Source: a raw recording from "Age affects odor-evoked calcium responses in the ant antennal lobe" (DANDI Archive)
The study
The authors image odour-evoked calcium in the antennal lobe of living clonal raider ants (Ooceraea biroi), about two weeks old (nurse-like) or two months old (forager-like), to ask whether odour coding differs with age. Ants received five general odorants, two alarm pheromones or paraffin oil solvent; odorants were at 3% or 48%.

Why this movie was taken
It is one recording of that collection, not chosen for what it shows: a 60-day-old worker given 48% ethanol, a general odorant, triggered from 2.4 to 7.4 s (arrival at the antennae is not marked). Two-photon GCaMP6s in Orco-positive olfactory sensory neurons reports calcium in their axons in the glomeruli. Right antennal lobe; up is lateral, right anterior. Top row: mean of 4 planes 25-70 µm deep; bottom: mean of 4 planes 85-130 µm deep, with separate contrast; glomeruli outside these planes are missed. Left: fluorescence. Right: change from the mean of the first 3 volumes (dark grey none, brighter a rise, black a fall), smoothed. 40 volumes, 1.21 s apart, 0-47.18 s; 0.385 µm per pixel. Planes are aligned in x and y only: depth shifts can cause flicker or mottling, and bleaching slow dimming.

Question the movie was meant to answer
Does fluorescence in the antennal lobe change around the ethanol stimulus, and if so where, when and for how long?

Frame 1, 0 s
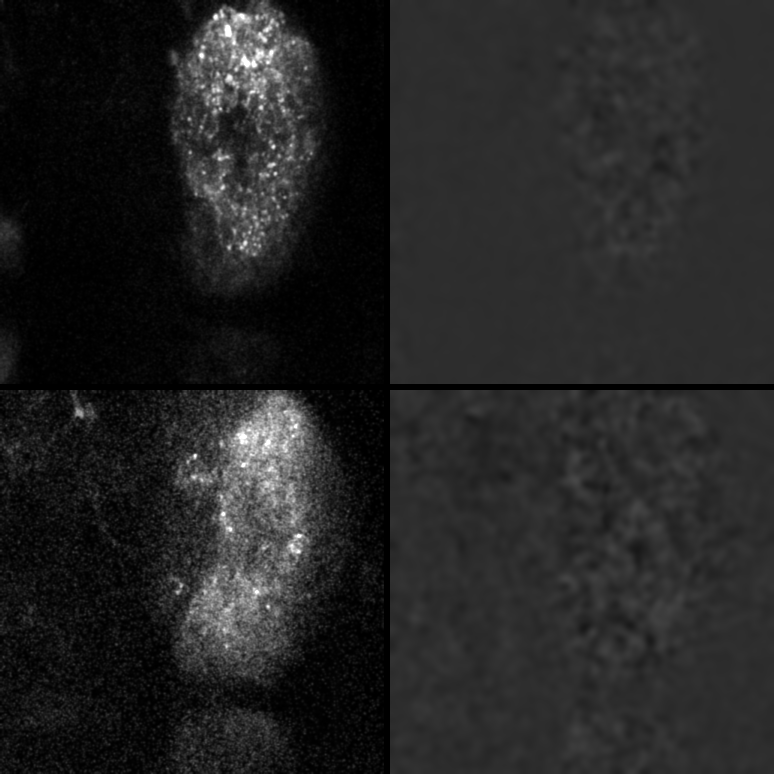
The antennal lobe is the ant's first olfactory relay. Sensory neurons in the antenna send axons into it, and in insects generally, neurons expressing the same receptor converge on the same glomerulus, so an odour is represented by which glomeruli are active. Orco is the co-receptor that odorant receptors need to form an odour-gated channel. When an odour opens it, the neurons fire, calcium enters their terminals and GCaMP6s brightens. The signal is therefore the lobe's sensory input, not the output of its projection neurons. Clonal raider ants have about 500 glomeruli, and this experiment asks which of those in these planes ethanol recruits in an old, forager-like worker.

At 0 s, before the trigger, the axons are at rest. Their baseline GCaMP6s fluorescence outlines an oval lobe in the superficial planes, studded with bright puncta that are densest laterally, probably varicosities or terminals. The darker centre has little labelled axon and may be a core of unlabelled neurites. Deeper, the label forms a lateral and a medial mass. A dim mass across the medial gap may be the opposite lobe. The change maps show only fine mottling, with no glomerulus-sized rise, but this volume is part of its own baseline, so that is expected.

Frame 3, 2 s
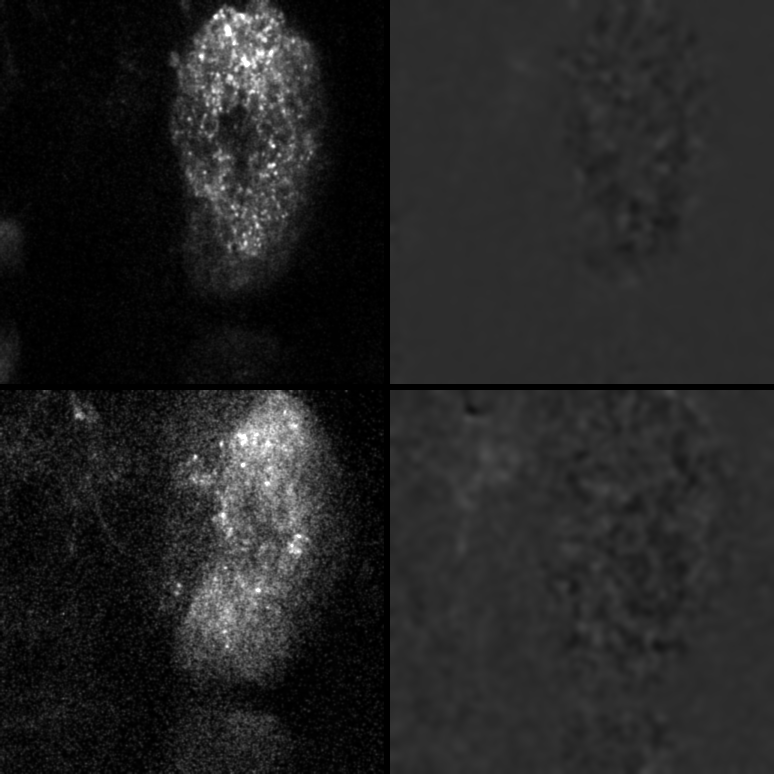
The sensory axons remain at rest through 2 s. This volume falls right at the trigger, so ethanol has probably had no time to reach the antennae, open Orco channels and raise terminal calcium. The same bright puncta persist in both depth ranges, and no glomerulus-sized patch rises.

What does change is a slight, patchy fall across the whole lobe, together with a faint rise in the tissue posterior to it in the deeper planes, where thin processes become a little clearer and a bright spot loses signal along its edge. Opposite changes inside and outside the lobe, without glomerular outlines, suggest that the brain moved slightly in depth, perhaps from breathing, haemolymph pumping or muscle activity, rather than inhibition of the sensory neurons.

This volume also belongs to the baseline, so these fluctuations show how much the signal varies without a clear odour response. A real response should exceed them, keep a glomerular shape and last several volumes.

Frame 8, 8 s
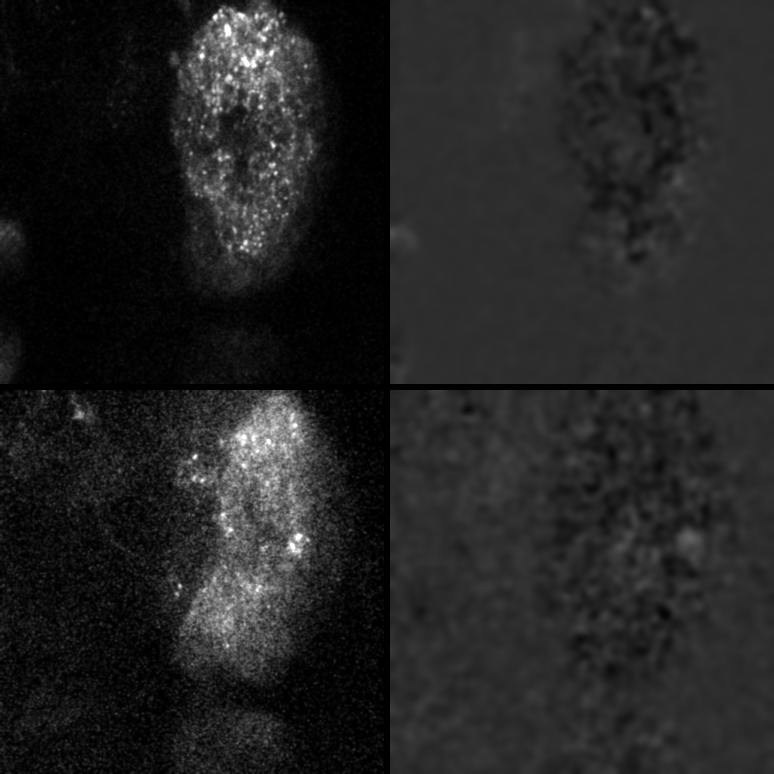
The sensory axons may be starting to answer the ethanol, but at only one site. At the anterior edge of the deeper lobe, over a cluster of bright puncta, a compact patch rises by about 14% at 7 s and 22-25% at 8 s, against a slight fall in the lobe around it. It is roughly 8-10 µm across, a plausible glomerular size, so one group of terminals that probably share a receptor may be taking in calcium. The onset comes nearly 5 s after the trigger, perhaps because of odour delivery time plus slow GCaMP6s build-up.

Two volumes are not yet proof. The diffuse rise in the tissue posterior to the deeper lobe grew to about 12% at 4 s, stayed near 10% to 6 s and is now fading, so the brain was probably still moving in depth. The axons elsewhere show a deepening patchy fall, while faint rises appear along the superficial lobe's anterior-medial margin and in a small body posterior to it. Movement, possibly with bleaching, explains this better than inhibition, and could also bring the bright cluster into focus. No other glomerulus-sized rise stands out.

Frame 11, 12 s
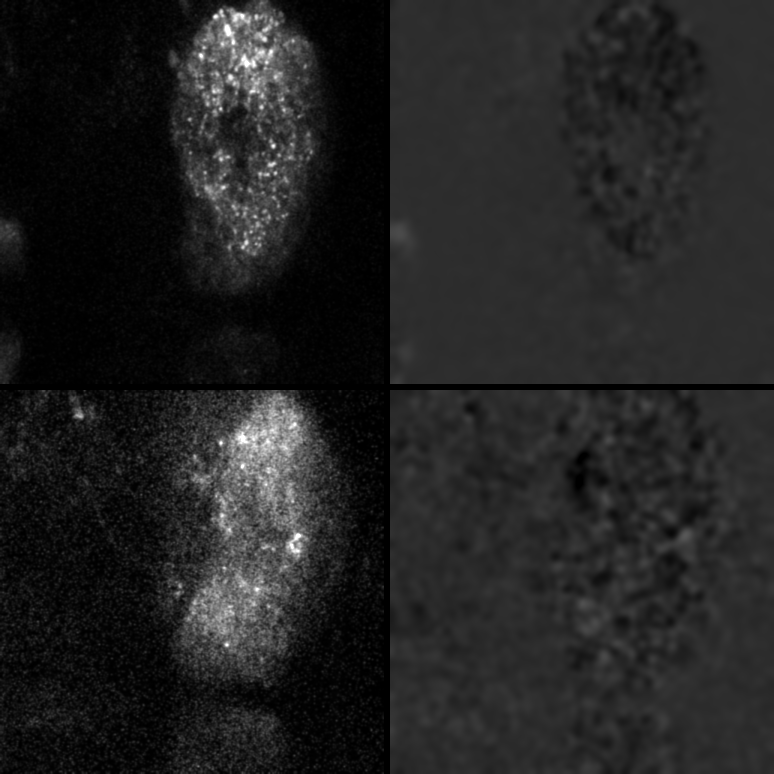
The one candidate ethanol response is weakening but has not gone. The patch at the anterior edge of the deeper lobe stays near 20% at 10 s, falls to about 15% at 11 s and to about 10%, roughly half its peak, at 12 s, without spreading. If these terminals did respond, they are probably pumping out calcium after the odour pulse ended, with GCaMP6s decay slowing the apparent recovery.

Movement remains a serious rival. Along the posterior edge of the lateral mass, another punctate cluster blurs and dims, leaving a sharp local fall at 11-12 s. Puncta slipping out of focus probably explain that fall better than suppressed sensory input, and a shift could also have altered the patch. A small body posterior to the superficial lobe brightens by up to 20% at 11 s, but the field cuts it off and it lies outside the lobe.

In the medial mass, a faint patch appears at 10 s, nearly vanishes at 11 s and returns at 12 s, so it is no more than flicker. The superficial axons show only the patchy fall. In another 48% ethanol recording of the same ant, two superficial patches rise by about 30-50% at this time; here the same places dim by 5-7%.

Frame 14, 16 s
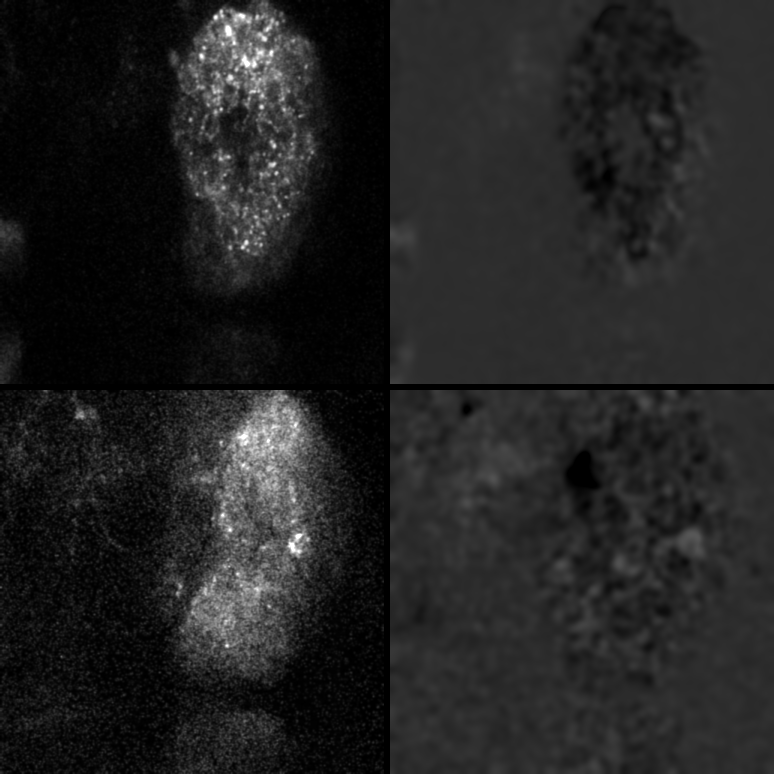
The sensory terminals at the one candidate site brighten again, but whether ethanol drives them is still unclear. The patch at the anterior edge of the deeper lobe, which never fell below about 10%, rebuilds from 13-15 s to about 21% at 16 s, over its persistent ring of bright puncta. A signal almost 9 s after the trigger ended does not by itself exclude odour: in another recording of this ant, 3-hexanone keeps this same region bright well past 16 s, and fly sensory axons can also stay active after an odour ends (PMC5960692). A dip followed by a second peak is less expected from one pulse, unless ethanol lingers or the terminals fire irregularly.

The surroundings favour movement. The punctate cluster on the posterior edge of the lateral mass has lost about 30% of its fluorescence since 9 s and stays dim, though some puncta remain faintly visible. By 16 s, tissue posterior to the lobe brightens diffusely and a fine curved process is visible. The superficial axons darken abruptly at 16 s, most along the posterior edge, while a faint rise borders the anterior side. That uneven pattern suggests a tilt or depth shift more than inhibition or bleaching.

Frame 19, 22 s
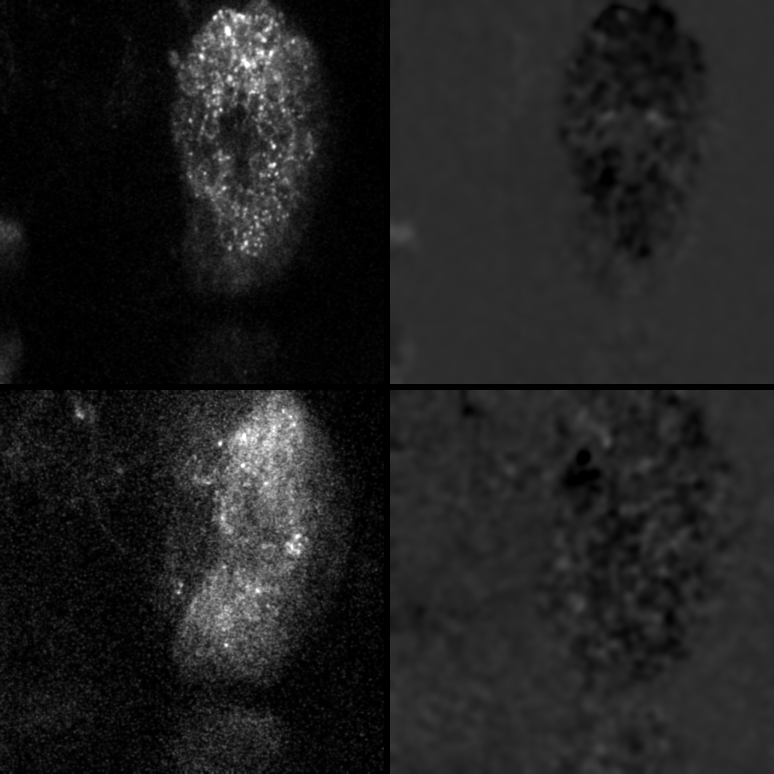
The sensory terminals at the one candidate site lose their rise, and no other glomerulus takes over. The patch at the anterior edge of the deeper lobe falls from about 20% at 17 s to 12-15% at 18-21 s, then disappears within one volume by 22 s, though its bright puncta remain, slightly rearranged. In all it has stayed raised for about 14 s, with a dip near 12-13 s. Lingering ethanol, spontaneous firing or refocused puncta could each explain that; the sudden final loss, after several steady volumes, looks more like a shift in focus than calcium clearance. A spot at the posterior edge of the medial mass also brightens by about 20% at 18 s, but halves by the next volume and then fades.

Movement still fits best, although not as a simple return. The diffuse rise posterior to the lobe fades by 18-19 s, before the patch does, and the fine curved process is sharpest at 18 s and fainter by 22 s. The dimmed posterior cluster stays low, its deep fall breaking into smaller spots. The superficial axons recover partly at 17-18 s, then dim again by 22 s; bleaching would not reverse, so it cannot explain this alone.

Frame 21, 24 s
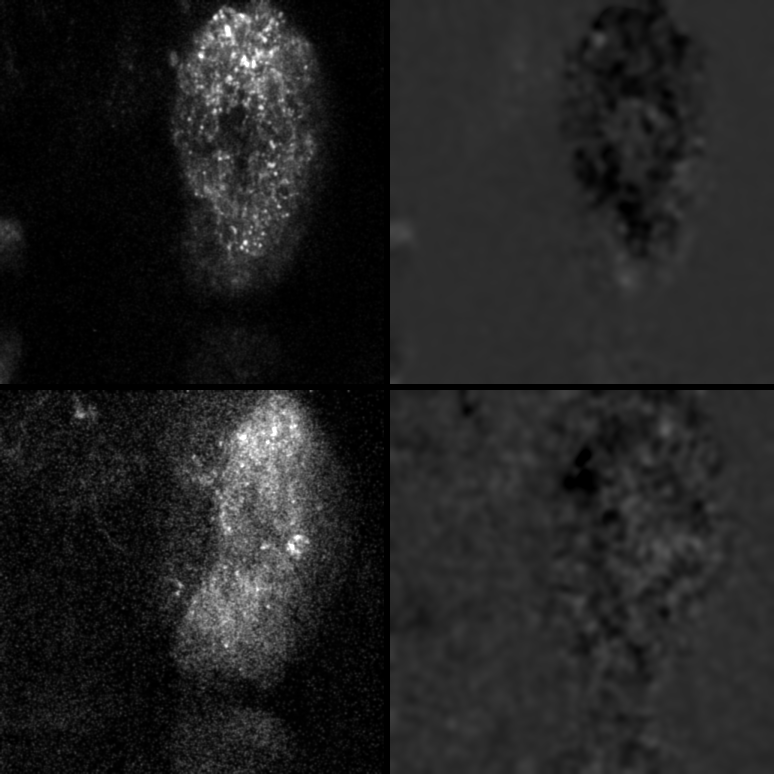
The ant's brain is probably shifting or tilting in depth again, and the sensory terminals give no convincing ethanol response. About 16 s after the trigger ended, the candidate region at the anterior edge of the deeper lobe brightens in a new form. At 23 s its rise is a faint ring of roughly 10%, and beside it, about 10 µm posterior, a separate spot rises by almost 20%; by 24 s the two blend into a weaker rise across the anterior part of the lobe. The ring shape does not rule out calcium: in another recording of the same ant, 3-hexanone evokes a ring and an adjoining spot here. These are therefore terminals that can respond to odour, though this brightening is late for ethanol and could be spontaneous.

The superficial axons change at the same time. They darken at 23-24 s, most along the posterior edge and toward the medial end, while faint rises border the anterior-medial margin and medial tip. This opposite change at opposite edges resembles the 16 s shift, when the candidate patch was also strong. Other small spots in the deeper lateral mass brighten too. Movement can therefore account for the rises here, without excluding activity.

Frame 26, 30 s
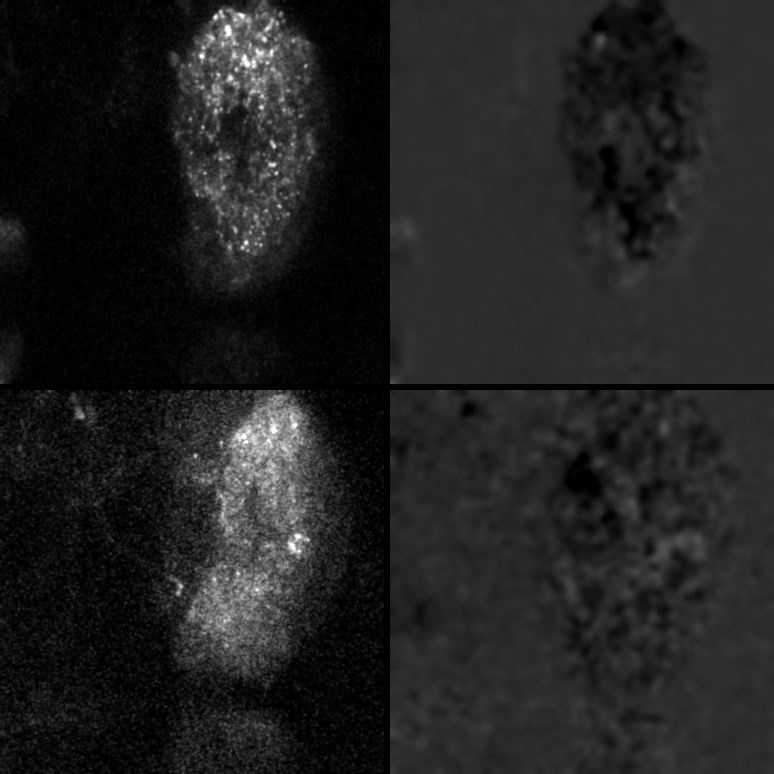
The sensory axons still give no convincing ethanol response, 17-23 s after the trigger ended. At the anterior edge of the deeper lobe, the strongest rise is no longer at the first candidate site but at the spot about 10 µm posterior to it, which reaches nearly 30% at 25 s and slips to about 18% by 30 s. The original site stays only weakly raised, at roughly 8-15%, over the same bright puncta. The 24 s weakening of the spot was therefore only a dip. Such uneven changes at neighbouring terminals are hard to explain by slowly decaying calcium from one odour pulse at a single glomerulus, although spontaneous firing remains possible.

Small depth movements probably continue. The fine curved process posterior to the lobe is visible at 24, 27 and 28 s but hard to see at 25 and 30 s. The superficial axons recover partly by 28 s, then darken slightly again by 30 s, so bleaching alone cannot explain their fall. The cluster on the posterior edge of the lateral mass stays dim, which suggests a lasting displacement underneath these fluctuations. No other glomerulus-sized rise persists.

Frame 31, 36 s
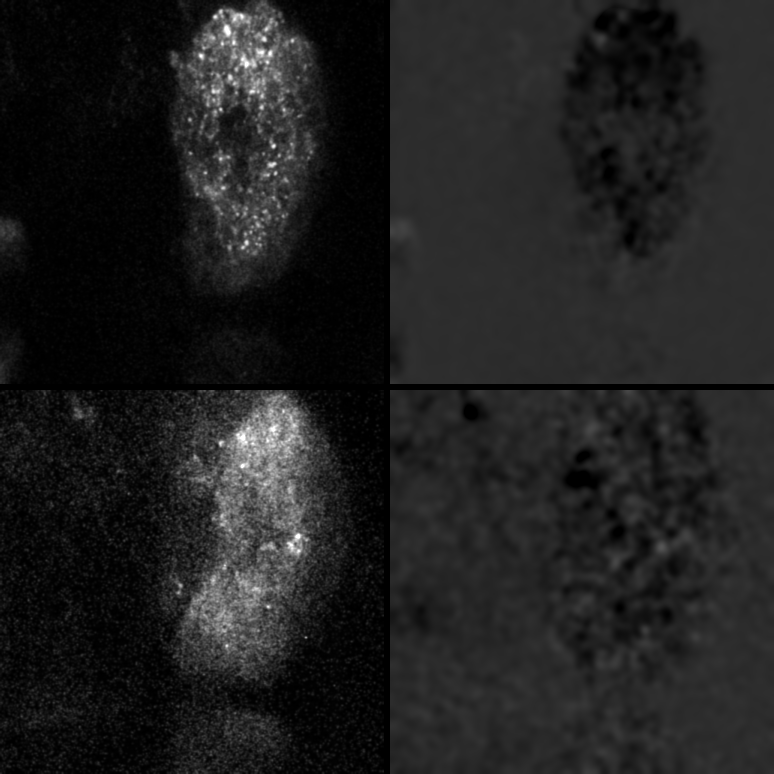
The sensory axons stay without a clear ethanol response 24-29 s after the trigger ended, and the candidate region at the anterior edge of the deeper lobe largely subsides. Its irregular rise breaks into streaks by 31 s, is hardly distinguishable from the mottling at 35 s and leaves only a speck at 36 s, at the posterior of its two sites. The bright puncta persist but form a smaller, dimmer cluster, so less of this group of terminals is probably in focus. A slow fall in calcium is possible, but the single-volume losses at 31 and 35 s, when the deeper lobe as a whole is also low, look more like focus.

The superficial lobe favours movement: the faint rises along its anterior-medial margin and medial tip fade over the same interval. The strongest falls along its posterior edge also soften by 36 s, leaving a more even dimming, deepest laterally. There the fall has been nearly steady since the start, reaching almost 20%, so bleaching probably contributes, perhaps with a lasting depth offset. The deep fall at the cluster on the posterior edge of the deeper lateral mass shrinks at 34-35 s but the cluster stays dim, so that tissue has probably not returned to its starting position.

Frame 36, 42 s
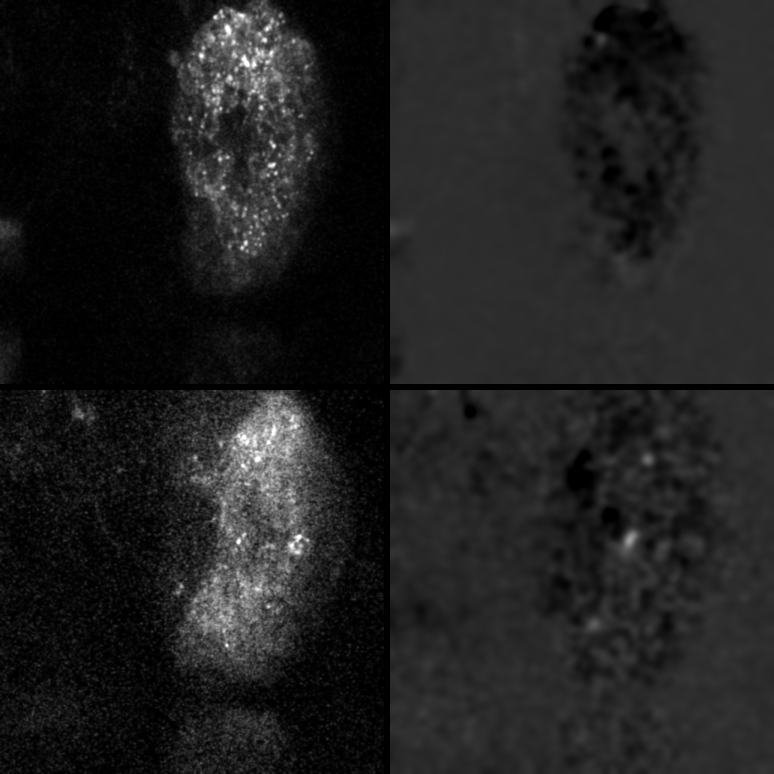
Ethanol-driven input still fails to appear, but 33-35 s after the trigger ended new sites brighten inside the deeper lobe. A small, sharp rise of about 40% appears within one volume at 41 s near the junction of the lateral and medial masses and strengthens slightly at 42 s, where a tight group of bright puncta now stands out. It is about 5 µm across, smaller than the earlier candidate patch but stronger. A spot of lost signal lies beside it, but that fall was already there well before the rise, so it is not the same puncta moving sideways. Weaker rises begin in the same volume in the medial mass and farther out in the lateral mass, while a small area on the posterior edge falls. Changes starting together at separate places fit a depth shift better than independent firing, although a brief calcium rise in a few terminals remains possible.

Movement is evident elsewhere. The superficial axons darken sharply at 39 s, most along the posterior edge and toward the medial end, then partly recover by 42 s, and a fine process posterior to the deeper lobe shows faintly again. The earlier candidate site keeps its bright puncta without regaining a clear rise, and the posterior cluster stays dim.

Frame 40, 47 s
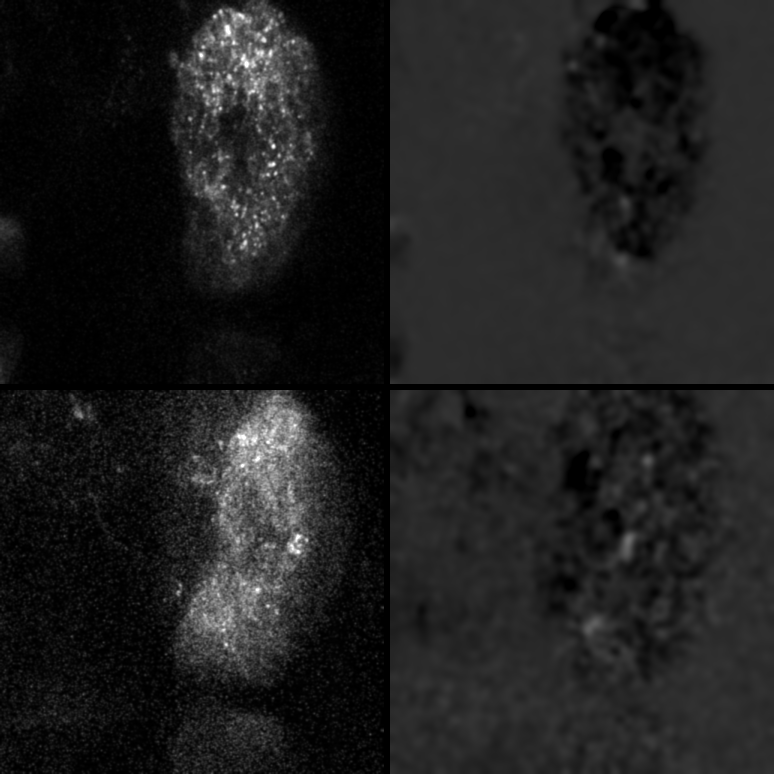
The recording ends without convincing ethanol-driven input, almost 40 s after the trigger ended. At the junction of the two deeper masses, the rise is strongest and elongated at 44 s, near 47%, then roughly halves through 47 s as its tight group of puncta dims. A fast rise and slower decline would suit a calcium event in a few terminals. The older fall beside it does not decide the matter, but the other rises and the local fall that began with it still favour a change in focus.

In the posterior part of the medial mass, the faint patch strengthens to about 15% at 45 s and about 17% at 47 s. It is near glomerular size and outlasts single-volume flicker, yet is too late to assign to the odour. The posterior edge of the superficial lobe keeps recovering to 46 s, so tissue position probably differs from that at 39 s; at 47 s the superficial axons darken again, with a faint rise at the medial tip, as in earlier shifts.

Overall, the rise beginning at about 7 s at the deeper lobe's anterior edge is the only change within the lobe timed plausibly for ethanol, and its uneven course to 21 s and later rises around it leave it unproven. Weak responses, or glomeruli outside these planes, could have been missed.

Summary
Odorant receptors work with Orco to excite antennal sensory neurons, whose axons carry the odour signal into the antennal lobe's glomeruli. GCaMP6s reports calcium in these axons, so the movie shows sensory input only. At rest (0-2 s), the axons outlined the lobe with bright puncta, probably varicosities or terminals. After the 2.4-7.4 s trigger, one group of terminals at the deeper lobe's anterior edge brightened from about 7 s, peaked near 22% at 8-10 s, halved by 12-13 s, peaked again at 16 s and lost its rise abruptly at 22 s. From 23 to 30 s a weak ring returned there, with a stronger spot about 10 µm posterior. Meanwhile a punctate cluster on the deeper posterior edge lost about 30% of its fluorescence at 9-13 s and stayed dim. The superficial axons dimmed almost steadily, by about 18% overall, with brief deeper falls and faint rises at the opposite edge. Slow bleaching or drift probably explains the steady part, and depth movement the brief part. Small deeper rises from 41 s, at the junction of the two masses and in the medial mass, began together and came too late to assign to ethanol.

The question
The movie answers this only partly. Fluorescence does change, but no change can be assigned confidently to ethanol. The only well-timed candidate in the lobe is a patch 8-10 µm across at the deeper lobe's anterior edge, raised unevenly from about 7 to 21 s. Its length is no objection: in this ant, 3-hexanone brightens the same region for more than 20 s. But in another 48% ethanol recording of the same ant this site does not rise, while two superficial patches do, by about 30-50%, peaking at 10-11 s. Here those two places only dim. The ethanol pattern is therefore not reproduced, whether because of delivery, adaptation, focus or variable response. The superficial falls are not good evidence of inhibition. A strong, widespread response in these planes is unlikely; a weak one, or one in unimaged glomeruli, is not excluded. Matched solvent trials, and more ethanol repeats with depth correction, are needed.

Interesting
1. The terminals at the deeper lobe's anterior edge brightened repeatedly. The later ring with its neighbouring spot resembles what 3-hexanone evokes here, so they are probably odour-responsive; they may fire spontaneously or to lingering odour, or their bright puncta may exaggerate focus shifts. The early peaks came with small opposite-edge changes in the superficial lobe, but the largest such change, at 39 s, brought almost none. I lean towards focus, with low confidence. Analysing single planes with depth correction, in trials with ethanol, solvent and no odour, would separate these.

2. The superficial axons darkened briefly at about 16, 23-24, 39 and 47 s, and slightly at 30 s, usually most along the posterior edge. Haemolymph pumping or muscle contraction may tilt the brain every 7-9 s. I am fairly confident of movement but unsure of rhythm or cause, since there are few cycles, one is shallow, and 1.21 s sampling could disguise faster motion. Faster imaging with a calcium-independent label, alongside video of the body, would test this.

3. The superficial lobe keeps a dark core with little labelled axon throughout. It could contain projection-neuron or local-neuron neurites, with glomeruli arranged around it. The sparse label is clear, but its identity is a guess. Filling projection neurons with dye and staining synapses in the same brain would show what occupies it.

